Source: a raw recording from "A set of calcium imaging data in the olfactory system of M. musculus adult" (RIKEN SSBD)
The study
The authors use in vivo two-photon GCaMP imaging at several levels of the olfactory system, from sensory neurons to mitral/tufted cells, to compare activity during nasal airflow and during odors.

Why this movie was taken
It is one of many trials in a series with airflow rates of 50, 100, 200 and 300 (probably mL/min); this is rate 50, field posterior3, trial 4. It films olfactory sensory neuron axon terminals in glomeruli of the olfactory bulb of a living mouse. GCaMP (variant not recorded) brightens when calcium rises. Both panels show the same 509 x 509 µm field (1.99 µm per pixel). Left, gray: lightly smoothed fluorescence at fixed contrast. Right: dF/F against the mean of 0-9 s; black no change, red +12%, yellow +32%, white +60% or more, blue -10%, cyan -20%. There are 104 frames, 0.429 s apart (3-frame running mean), covering 0.0-44.2 s of a 45 s recording. Stimulus times are not recorded; onset near 13 s is only inferred from sampled trials of the series, and the end is unknown. There is no breathing trace and no motion or bleaching correction. The scan cannot resolve sniffs, and fast flicker or banding may be aliasing. The trial was not chosen for its content and may be uneventful.

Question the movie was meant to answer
Does calcium in sensory neuron terminals change during nasal airflow at this rate, and if so where and when?

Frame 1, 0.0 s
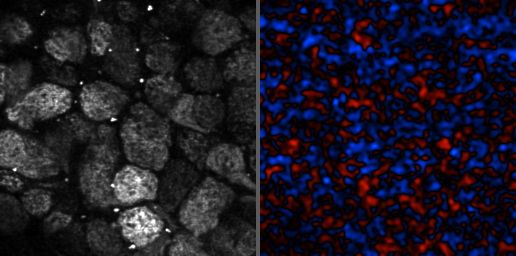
Sensory neuron axons from the nose end here in glomeruli, the rounded territories roughly 50-120 µm across that pack the bulb surface. From other work, each glomerulus collects axons from neurons expressing the same odorant receptor, so it acts as one input channel. Spikes arriving at the terminals open calcium channels, and the calcium drives glutamate release onto mitral, tufted and periglomerular cells, while inhibitory feedback onto the terminals limits that release. GCaMP in the axons therefore reports presynaptic input. The dim seams between glomeruli are probably occupied largely by unlabelled juxtaglomerular cell bodies and glia.

The trial asks whether airflow alone drives this input. Some sensory neurons are known to respond to mechanical stimulation as well as odorants, apparently through the same cAMP cascade, although traces of odor in the air could also excite them.

For now the terminals appear to be at baseline. The dF/F map is a fine mosaic of small rises and falls that ignores glomerular borders, as expected from detection noise; a real input would lift a whole glomerulus or a coherent part of it. Two neighbouring glomeruli have much brighter resting fluorescence, but this could reflect denser axons, stronger GCaMP expression or higher resting calcium, and does not show a response.

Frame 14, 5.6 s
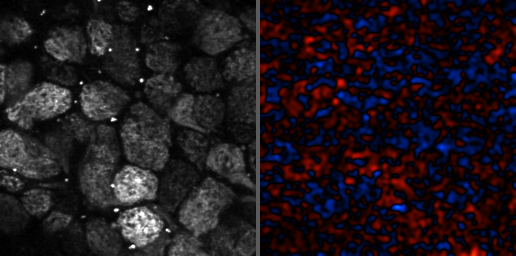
The terminals remain near rest, with no sustained calcium entry in any glomerulus through 5.6 s. This fits a pre-stimulus period, if airflow does begin near 13 s.

The uniform-noise reading needs one refinement: the upper of the two bright neighbours dips coherently by several percent at 0.9 s, partly recovers by 1.7 s and leans slightly positive at 5.6 s. Its sensory axons may be sharing small changes in spontaneous or breathing-driven firing, since co-converging axons share a receptor and similar input. The swing is close to the flicker elsewhere, however, and undersampled sniffing or slight focus shifts could produce it, so it is not a secure event.

The narrow border between the two bright glomeruli alternates in sign, while their interiors do not follow. This probably reflects slight tissue movement across a steep brightness edge rather than calcium. Resting brightness and glomerular outlines are otherwise unchanged.

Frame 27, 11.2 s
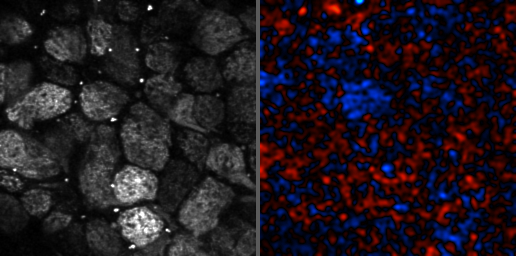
The sensory axons of one mid-sized glomerulus, up and to the left of the field's centre, now carry somewhat less calcium than at baseline. The fall starts patchily at 10.3 s and by 11.2 s covers most of the glomerulus, at roughly 5-10%. It follows the glomerulus's territory while its outline stays put, so it is harder to dismiss as noise than the earlier flicker. Another glomerulus nearer the top also leans negative from 9.4 s, but less uniformly.

If the fall is real, fewer spikes are probably reaching these terminals and calcium is being cleared faster than it enters; a lull in breathing-driven firing could do this. Stronger GABAergic or dopaminergic presynaptic inhibition is another possibility. A slight focus change or sniff aliasing could also contribute, and persistence will help decide.

The dip precedes the inferred 13 s onset, so it cannot be assigned to airflow. No glomerulus shows sustained calcium entry; the weak rise across the middle at 9.4 s crosses glomerular borders and fades.

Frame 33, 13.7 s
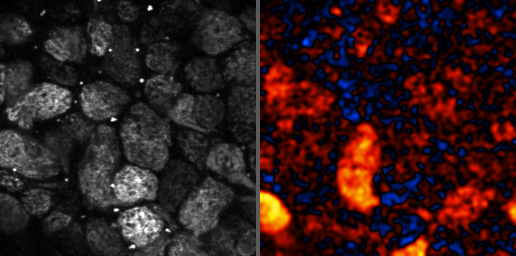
The sensory axons of selected glomeruli now receive a strong input, with spikes probably opening terminal calcium channels faster than calcium can be cleared. The dim glomerulus at the lower left edge leads: its calcium is already up by about 13% at 13.3 s and reaches nearly 30% by 13.7 s, when the elongated one beside the upper bright neighbour averages about 15%. Others at the bottom and right edges join in, with weaker rises at lower right, upper left and right of centre.

Calcium follows whole glomerular territories while outlines hold still, so tissue movement is unlikely. The two brightest neighbours do not join the rise; the upper one only loses a gain of 3-5% that had built up by 12.4-13.3 s, no larger than its earlier wander. The timing fits the inferred airflow onset. Such selectivity suggests receptor-defined inputs differ in sensitivity, but cannot separate mechanical responses from trace odor.

The elongated glomerulus's lower half appears to lead, though line-by-line scanning plus frame averaging could create that order. The earlier negative glomerulus largely recovers before this without joining the response, leaving its dip unexplained.

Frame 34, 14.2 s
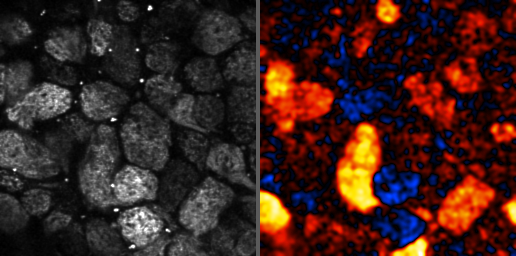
The sensory input is strengthening and recruiting more channels, while terminals in a few other glomeruli lose calcium. The elongated glomerulus climbs to about 30%. Its upper half largely catches up, so the earlier lead of the lower half need not mean calcium spread through the glomerulus. The upper-left pair, the large lower-right glomerulus and a small one at the top now fill coherently at lower amplitudes, probably because their axons are less sensitive or are recruited later; frame averaging also stretches the apparent rise. The dim-responding glomerulus near the top gains only about 5%.

The two brightest neighbours now fall by roughly 4%, as does the glomerulus that dipped at 11.2 s. Active glomeruli could be recruiting interglomerular inhibition through presynaptic GABA-B or D2 receptors, which limits calcium entry, although other work finds the GABA-B form largely confined to the active glomerulus itself (PMC7335155). Reduced spontaneous or breathing-driven firing would look the same. A slight focus change remains possible although outlines hold, and the third glomerulus's earlier dip weakens any stimulus-specific reading there.

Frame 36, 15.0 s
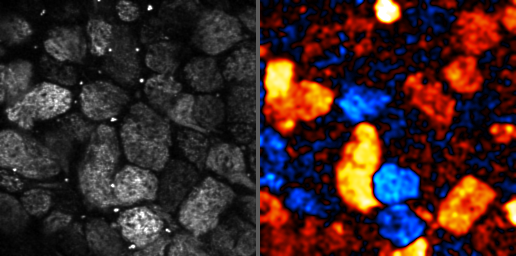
The sensory inputs now diverge in time course: some channels keep loading calcium, others have already peaked, and suppression deepens elsewhere. The small glomerulus at the top climbs to about 60%, where the display tops out, and the left-edge member of the upper-left pair to about 40-45%. The elongated glomerulus peaks at 14.6 s, near 35-38%, and has begun to slip by 15.0 s, so clearance there already matches or slightly exceeds entry. The lower-left-edge glomerulus, among the first to respond, peaks near 35% at 14.2 s and falls to about 11%. Its axons have probably cut their firing sharply, through adaptation in the cilia, brief stimulus access or depolarization block. Presynaptic inhibition could contribute, but would have to act unevenly.

The upper bright neighbour sinks to about -15%, and the lower one and the mid-upper-left glomerulus to about -10%. Territories at the left edge and lower left join them. Such falls imply appreciable resting calcium, probably from ongoing firing. Opposite changes across a sharp shared border, deepening over successive frames, make a simple focus shift less likely, but cannot separate lateral inhibition from reduced drive in the nose.

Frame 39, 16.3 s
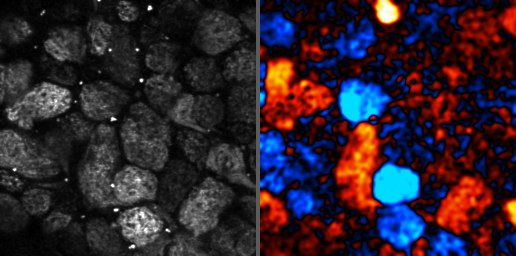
The sensory input is now fading in every clear responder while suppression deepens, so the loss of terminal calcium is no longer limited to a few channels. The elongated glomerulus is already down to about 25% at 15.4 s, its lower half falling fastest, and reaches roughly 15% by 16.3 s. The upper-left pair and the large lower-right glomerulus also decline, and the bottom-edge glomerulus is back near baseline by 16.3 s. The small top glomerulus remains the strongest, but it too passes its peak at 15.4 s: the display ceiling hid the start of the fall, and its fluorescence gain has dropped by about a fifth by 16.3 s. Receptor-neuron adaptation or waning drive probably lets clearance overtake calcium entry, but the unknown stimulus end leaves offset possible.

The upper bright neighbour reaches about -20% or lower, as does the left half of the mid-upper-left glomerulus. A territory at the upper left newly dips, and the glomerulus near the top swings from its brief 5% gain to about -6%, so one channel can gain calcium and then lose it. Slow GABA-B or D2 inhibition could outlast the activity that recruited it, though a field-wide fall in breathing-driven firing also fits. A paired rise and fall at a bright speck beside the mid-upper-left glomerulus reveals slight tissue movement, which may contribute locally.

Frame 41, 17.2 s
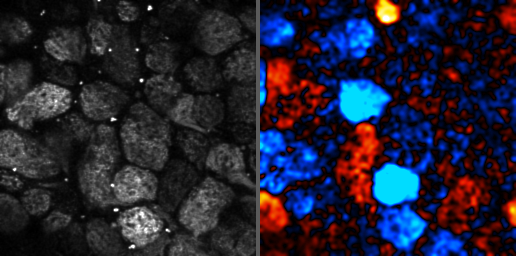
Excitation and suppression are separating further: terminals in most responding glomeruli keep losing calcium, while the suppressed ones sink deeper. The elongated glomerulus slips to roughly 7-8%, the left member of the upper-left pair to about 10%, and the right member and the large lower-right glomerulus to about 4%. The small top glomerulus continues its fall to about 35-40%, on much the same timescale as the others but from a higher peak.

The mid-upper-left glomerulus is at about -20% or below across most of its territory as its right half catches up, like the upper bright neighbour; the display saturates there, hiding further loss. The local movement artifact at its edge shrinks as this fall spreads, weakening movement as the cause. If lateral inhibition is responsible, it must outlast its drive; a lasting fall in those axons' own firing, perhaps with slow calcium clearance, fits as well.

The lower-left-edge glomerulus partly recovers, from a low near 7% at 15.4-15.9 s to about 12%, arguing against permanent adaptation there and against a simple shared stimulus offset. Renewed breathing-driven input is possible, but sniff aliasing could mimic it.

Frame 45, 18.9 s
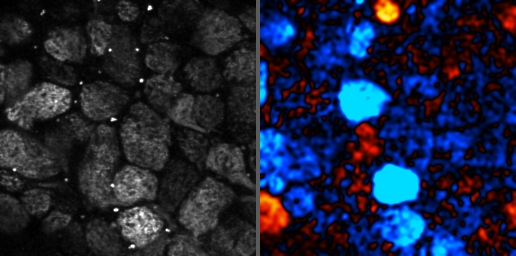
Most of the excitatory input has now worn off, yet the suppressed terminals show no sign of recovering. The upper-left pair fades steadily to near baseline, the large lower-right glomerulus keeps no net gain, and the elongated glomerulus loses calcium from its lower half first, holding only about 4-5% near its upper end. Its axons may differ in firing or local clearance, although the weak signal is now close to noise.

The mid-upper-left glomerulus and upper bright neighbour stay at or below -20%, and the lower bright neighbour sinks slightly further, towards -15%. Inhibition driven only by the fading glomeruli should begin to relax, so a lasting fall in these axons' own firing gains some weight. Slow D2 inhibition, or drive from channels still active here or outside the field, remains possible.

The small top glomerulus stops falling at about 18 s and holds near 26-29%, and the lower-left-edge glomerulus continues its recovery to about 14-15%. Two channels thus settle on a plateau after their first peak, which makes sniff aliasing less likely and suggests that weaker input continues. Faint losses across the centre and right could be bleaching or drift.

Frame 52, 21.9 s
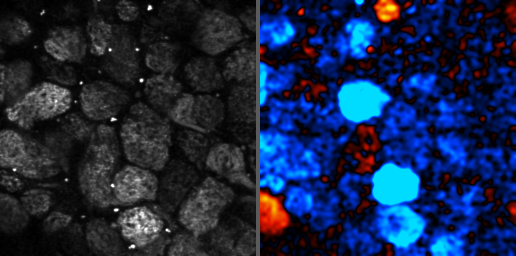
The sensory input has settled into a slow late phase: a few terminals still carry raised calcium while suppression holds or deepens. The small top glomerulus holds its plateau of about 25-29% until 21.0 s and then eases to roughly 20%, and the elongated glomerulus keeps only a patchy 2-4% near its upper end. The lower-left-edge glomerulus stays level at about 15%, so its axons probably still receive drive.

The mid-upper-left glomerulus and upper bright neighbour remain beyond the display floor; their fluorescence puts them near -27% and -30%, with the mid-upper-left one still deepening after 20.6 s. The lower bright neighbour sinks further, unevenly, to roughly -16%. Continued deepening as most visible excitation wanes favours a lasting loss of these axons' own firing over inhibition driven by the responders in view, though slow or remote inhibition remains possible.

Several former responders slip below baseline: the large lower-right glomerulus to about -4%, the bottom-edge one to about -5% and the left member of the upper-left pair to -7%, perhaps an after-response drop in firing. From 21.5 s, however, a faint loss of about 2-3% spreads across many glomeruli regardless of borders, so bleaching, drift or a breathing change could contribute to the smaller of these decreases.

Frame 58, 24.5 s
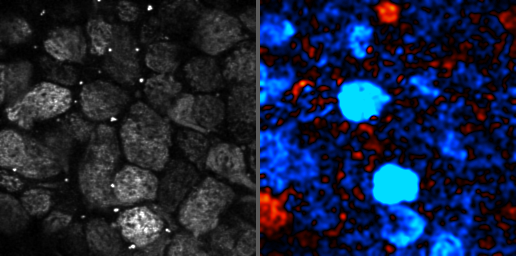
Terminals on both sides of the response turn back toward rest almost together, between about 23 and 24.5 s. The lower-left-edge glomerulus drops from its plateau near 15% to about 8%, and the small top glomerulus, already declining, to about 10%. Within the same second or so the lower bright neighbour climbs from -16% to about -11%, a small glomerulus at the lower left regains nearly its resting calcium, and the bottom-edge glomerulus begins to fill back in. The upper bright neighbour and mid-upper-left glomerulus still sit at the display floor, but their fluorescence has started to rise underneath it, from about -30% to -26% and from about -27% to -24%.

A shared turn in channels that were gaining and losing calcium points to one common event rather than separate local recoveries. The end of a stimulus lasting about 10 s is the likeliest, since repeat trials of this field turn at nearly the same time; the offset itself is not recorded. Clearance would then outpace the remaining drive in the excited axons, while ongoing firing resumes or presynaptic inhibition lifts in the suppressed ones.

The faint loss across many glomeruli partly lifts as well, which bleaching alone would not do. The large lower-right glomerulus stays slightly below baseline and the left member of the upper-left pair stays near -8%, so an after-response drop there remains possible.

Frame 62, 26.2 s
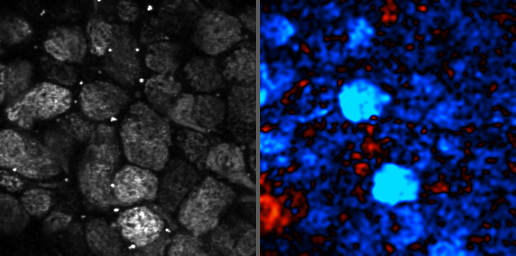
Both sides of the response keep relaxing toward rest, and the two deepest suppressions are now well into recovery. The small top glomerulus falls from about 10% to 3%, so its axons have lost nearly all their extra drive, while the lower-left-edge glomerulus, after its sharp drop, fades only slightly and holds about 8%.

The lower bright neighbour regains calcium, reaching about -7%. Specks inside the upper bright neighbour and the mid-upper-left glomerulus lift off the display floor by 25.7-26.2 s, and their underlying fluorescence has climbed to roughly -20%. Resuming spontaneous firing or waning presynaptic inhibition would each do this, and neither is favoured by timing alone.

A few positive patches remain at the elongated glomerulus's upper end, but that half averages close to zero, so they do not show continuing input. A paired rise and fall at the nearby bright speck shows slight displacement, which could contribute. The faint loss across many glomeruli returns, consistent with drift or a breathing change.

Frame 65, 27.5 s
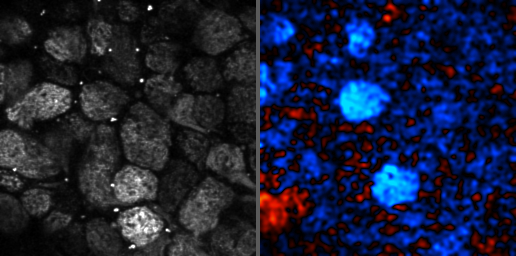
The sensory axons in the two most suppressed glomeruli are now visibly regaining calcium, continuing the recovery that began near 24 s. The mid-upper-left glomerulus and upper bright neighbour lift from the display floor to roughly -15 to -17%, leaving only patches at the floor, such as the upper bright neighbour's upper edge. Calcium entry must again exceed clearance there, probably because ongoing firing resumes or presynaptic inhibition relaxes. The lower bright neighbour is within a few percent of baseline, but the dipped glomeruli near the top and at the upper left stay around -10 to -12%. The channels began to recover almost together but regain calcium at different rates, so a common trigger with channel-specific recovery fits better than fully independent timing.

The lower-left-edge glomerulus holds about 8%, with a weak rise reaching its small round neighbour, so some input may persist. The elongated glomerulus's upper patch breaks into scattered specks, as expected of noise or slight displacement around baseline.

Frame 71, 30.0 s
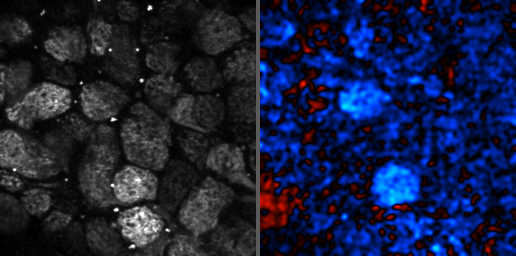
The suppressed sensory terminals regain more calcium, then pause, each glomerulus at its own level. The mid-upper-left glomerulus recovers from about -16% to -12%, and the upper bright neighbour reaches about -12% by 28.7 s before slipping back to -13 or -14% at 30.0 s; the dipped glomerulus near the top eases to roughly -8%. Ongoing firing is probably resuming, or presynaptic inhibition waning, at channel-specific rates. Within the mid-upper-left glomerulus, the left half fell first and now stays lowest, so its axons may differ in local inhibition or clearance, although uneven optical sampling could also contribute.

The small top glomerulus fades into noise by about 29 s, so its extra drive is essentially gone. The lower-left-edge glomerulus declines slowly to about 5%, making it the one clear remaining rise.

A faint loss again spreads across many glomeruli and ignores their borders, which suits drift, bleaching or a breathing change better than new inhibition. It would partly mask the recovery, and probably accounts for the pause.

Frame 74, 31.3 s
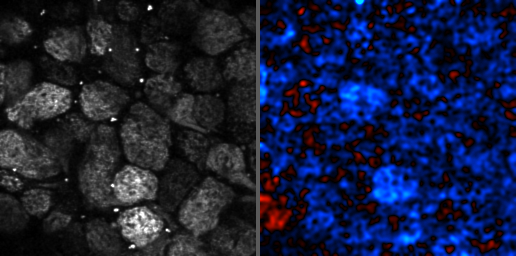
The sensory axons of the two most suppressed glomeruli keep regaining calcium, and the upper bright neighbour is now catching up, lifting steadily from about -13% to roughly -9%. The mid-upper-left glomerulus eases to about -9%, and its left half, the lowest part at 30.0 s, now nearly matches the right. That narrowing suggests the halves differed mainly in how far or how fast they recovered, rather than receiving lastingly separate inputs. Calcium entry is probably approaching its resting rate as ongoing firing resumes or presynaptic inhibition wanes; the gradual course does not choose between them.

The lower-left-edge glomerulus holds about 5%; its upper part looks patchier, but a rise this small breaks up easily against noise, so no change in its input is shown.

The rim between the bright neighbours loses its positive edge, and a speck at the top turns negative, which suggests slight displacement. Recovery across whole glomerular interiors is harder to explain that way, although the faint border-ignoring loss persists elsewhere.

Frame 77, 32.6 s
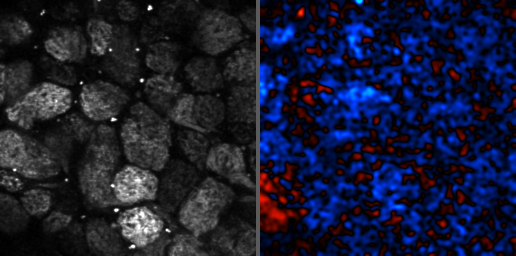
The upper bright neighbour's sensory axons are now close to resting calcium, having overtaken those of the mid-upper-left glomerulus. The upper bright neighbour climbs from roughly -9% to about -5%, which is near the limit of its own wander before the response. Its right side merges with the background by 32.2-32.6 s while its left side lags, so terminals within one receptor channel may recover unevenly, although the difference is now close to noise. The mid-upper-left glomerulus keeps a band near -8%, and the dipped glomeruli near the top and at the upper left also remain low. Resumed firing or waning presynaptic inhibition is still probably restoring calcium channel by channel.

The lower-left-edge glomerulus stays at about 5%, with the weak rise reaching its small neighbour above; some drive may persist there.

Faint horizontal banding crosses glomerular borders, so sniff aliasing or movement could shape small differences, including the mid-upper-left band.

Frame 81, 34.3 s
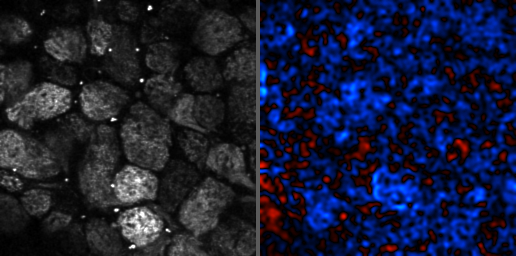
The sensory axons have almost stopped changing, and the upper bright neighbour's recovery levels off. The lower-left-edge glomerulus slips from about 5% to 2-4% and the weak rise in its small neighbour fragments. Calcium clearance may slightly outpace the remaining drive, but a shift of 2-3% in such dim tissue could equally be background or focus.

The upper bright neighbour stays at about -5 to -6%. The loss sharpens along its left rim while the adjoining tissue turns positive, so slight displacement probably shapes it, and weakens the idea that its terminals recover unevenly.

The mid-upper-left glomerulus's band breaks into softer patches near -6%, and the dipped glomerulus near the top eases slightly, suggesting that calcium there is still approaching rest. Faint rises near the elongated glomerulus and right of centre remain too patchy to indicate new input.

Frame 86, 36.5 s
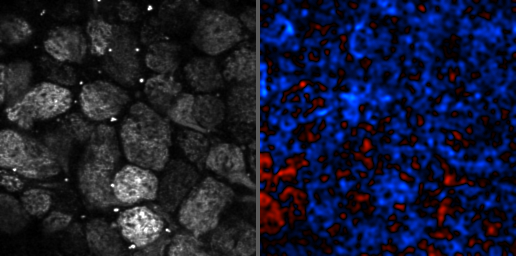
The sensory axons show no lasting change: the lower-left-edge glomerulus stays at about 3-4% and the suppressed glomeruli have stopped recovering. The weak rise looks fuller by 36.0-36.5 s and spreads into small neighbours and along the lower border of the large glomerulus above, but inside the first glomerulus it grows by only about 1%. Spread across several territories and a seam suggests a focus or background shift, to which dim tissue is especially sensitive, rather than renewed drive.

Opposite changes on facing edges of a bright glomerulus at the upper left, with partial rims on others, show tissue displacement from about 35.2 s. The upper bright neighbour's sharp negative rim softens by 36.0 s, leaving its interior near -5%, so at most a modest calcium deficit remains. The mid-upper-left glomerulus stays near -6%, again lowest in its left half. Recovery has therefore flattened, though movement now rivals these residual changes.

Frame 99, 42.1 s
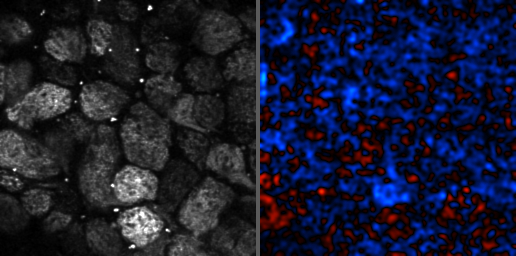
The sensory axons are close to rest, with only slight residues in a few channels. The lower-left-edge glomerulus still holds about 3-4%, while the rise in its small neighbours and along the seam above largely recedes after 37.3 s. A focus or background shift therefore probably supplied much of that spread; the part left inside the glomerulus fits weak continuing drive or slow calcium clearance, though residual baseline drift remains possible.

The upper bright neighbour's deficit shrinks to about -3 or -4% by 37.3-39.5 s, then averages about -5% at 42.1 s, concentrated in its left and lower part. A swing of 1-2% is no larger than this glomerulus showed before the response, so ordinary fluctuation in firing or slight displacement is enough to explain it. A positive rim flanked it at 37.3 s, and an upper-left glomerulus keeps a one-sided negative crescent.

The mid-upper-left glomerulus stays near -5%, lowest on its left, without further clear recovery. Rises near the large lower-right glomerulus cross borders and fade, so they do not indicate new input.

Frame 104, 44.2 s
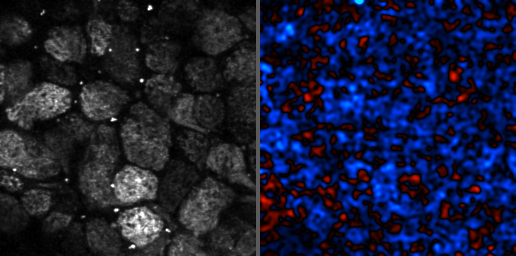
The sensory axons end the recording near rest, with no new glomerulus-wide input. The upper bright neighbour's small deficit softens from about -5% to -2% at 43.3 s and then, near -4%, blends into a faint loss spreading across many glomeruli, so only baseline fluctuation or slight focus change is needed. The lower-left-edge glomerulus fades to about 2%, with a few brighter patches; weak drive, slow clearance or baseline drift could each leave that residue. A few small positive patches in dim tissue fill no territory, so they are weak evidence for input.

Across the trial, terminal calcium did change, starting near 13.3 s: selected channels rose, most of them briefly, others fell for about 10 s, and gaining and losing channels turned back almost together near 24 s. The timing fits a period of airflow lasting about 10 s, but without stimulus or breathing records the movie cannot separate mechanical drive from trace odor, or presynaptic inhibition from reduced firing.

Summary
Sensory neuron axons sharing a receptor converge on one glomerulus, so terminal calcium reports that channel's presynaptic input. Until about 13 s the terminals stay near baseline, apart from wander of a few percent, including a 5% dip in the mid-upper-left glomerulus near 11 s. From 13.3 s calcium rises in selected glomeruli: the lower-left-edge one leads and peaks at 14.2 s, the elongated one peaks near 35% at 14.6 s, and the small top one reaches the display ceiling of 60% and peaks at 15.4 s. Meanwhile the two bright neighbours and the mid-upper-left glomerulus lose calcium; the upper bright and mid-upper-left ones pass -20% by about 17 s and reach roughly -30% and -27% by 22 s.

Most rises fade by 18 s, probably through adaptation or waning drive, but the small top and lower-left-edge glomeruli hold plateaus until about 21 and 23 s. Near 24 s excited and suppressed terminals begin to relax almost together, about 10 s after the rise began, probably because the stimulus ends. Suppression then fades at channel-specific rates. By 44.2 s the axons are near rest, with residues of about 5% or less.

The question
Yes for change, only partly for cause. Terminal calcium clearly changes, in both directions and in selected glomeruli. Rises start at 13.3-13.7 s and are strong at 14.2-15.0 s; suppression is deepest from about 18 to 23 s and much reduced by 31 s. Whole territories change while outlines hold, with whole-field shifts well under 1 µm, so movement cannot explain the main response. Changes of a few percent after about 30 s are no larger than baseline wander.

Three other trials at this rate show the same deep suppression and the same times of onset and turn, and a trial at rate 300 gives much larger rises in several glomeruli. The response is therefore tied to the stimulus protocol. The stimulus times are still unrecorded, and mechanical drive cannot be separated from trace odor or altered breathing. Other work also finds airflow responses in about half of glomeruli, differing between them (PMC13116878).

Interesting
1. Suppression outlasts most excitation, with opposite changes across the border between the elongated glomerulus and the upper bright neighbour. This could be slow presynaptic inhibition or reduced firing in the nose. GABA-B inhibition of these terminals is thought to act mostly within the active glomerulus (PMC7335155), and in the rate-300 trial, despite much more excitation, the mid-upper-left glomerulus hardly falls for the first 3 s; both count against simple lateral inhibition, without excluding it. The pattern is secure; the cause is not. GABA-B and D2 blockers on the bulb, plus imaging of receptor-neuron cell bodies, would separate them.

2. Responding channels differ in timing: the elongated glomerulus fades within seconds, the small top one drops to a plateau, and the lower-left-edge one peaks, falls to about 7% and recovers to about 15%. That fall and rebound recur in trial 3, but in trials 1 and 2 the same glomerulus stays high after its peak, so its state or access to the stimulus varies. I am sure of the differences, less of their cause. Filtered air, controlled sniffing and faster scanning would test this.

3. Gaining and losing channels turn back together near 24 s, yet recover at different rates. A shared stimulus end is the likeliest trigger, because the repeat trials turn at nearly the same time and the rate-300 trial changes sharply then. My confidence is fairly high for a common event and lower for its identity. A recorded valve signal and breathing trace would settle it.

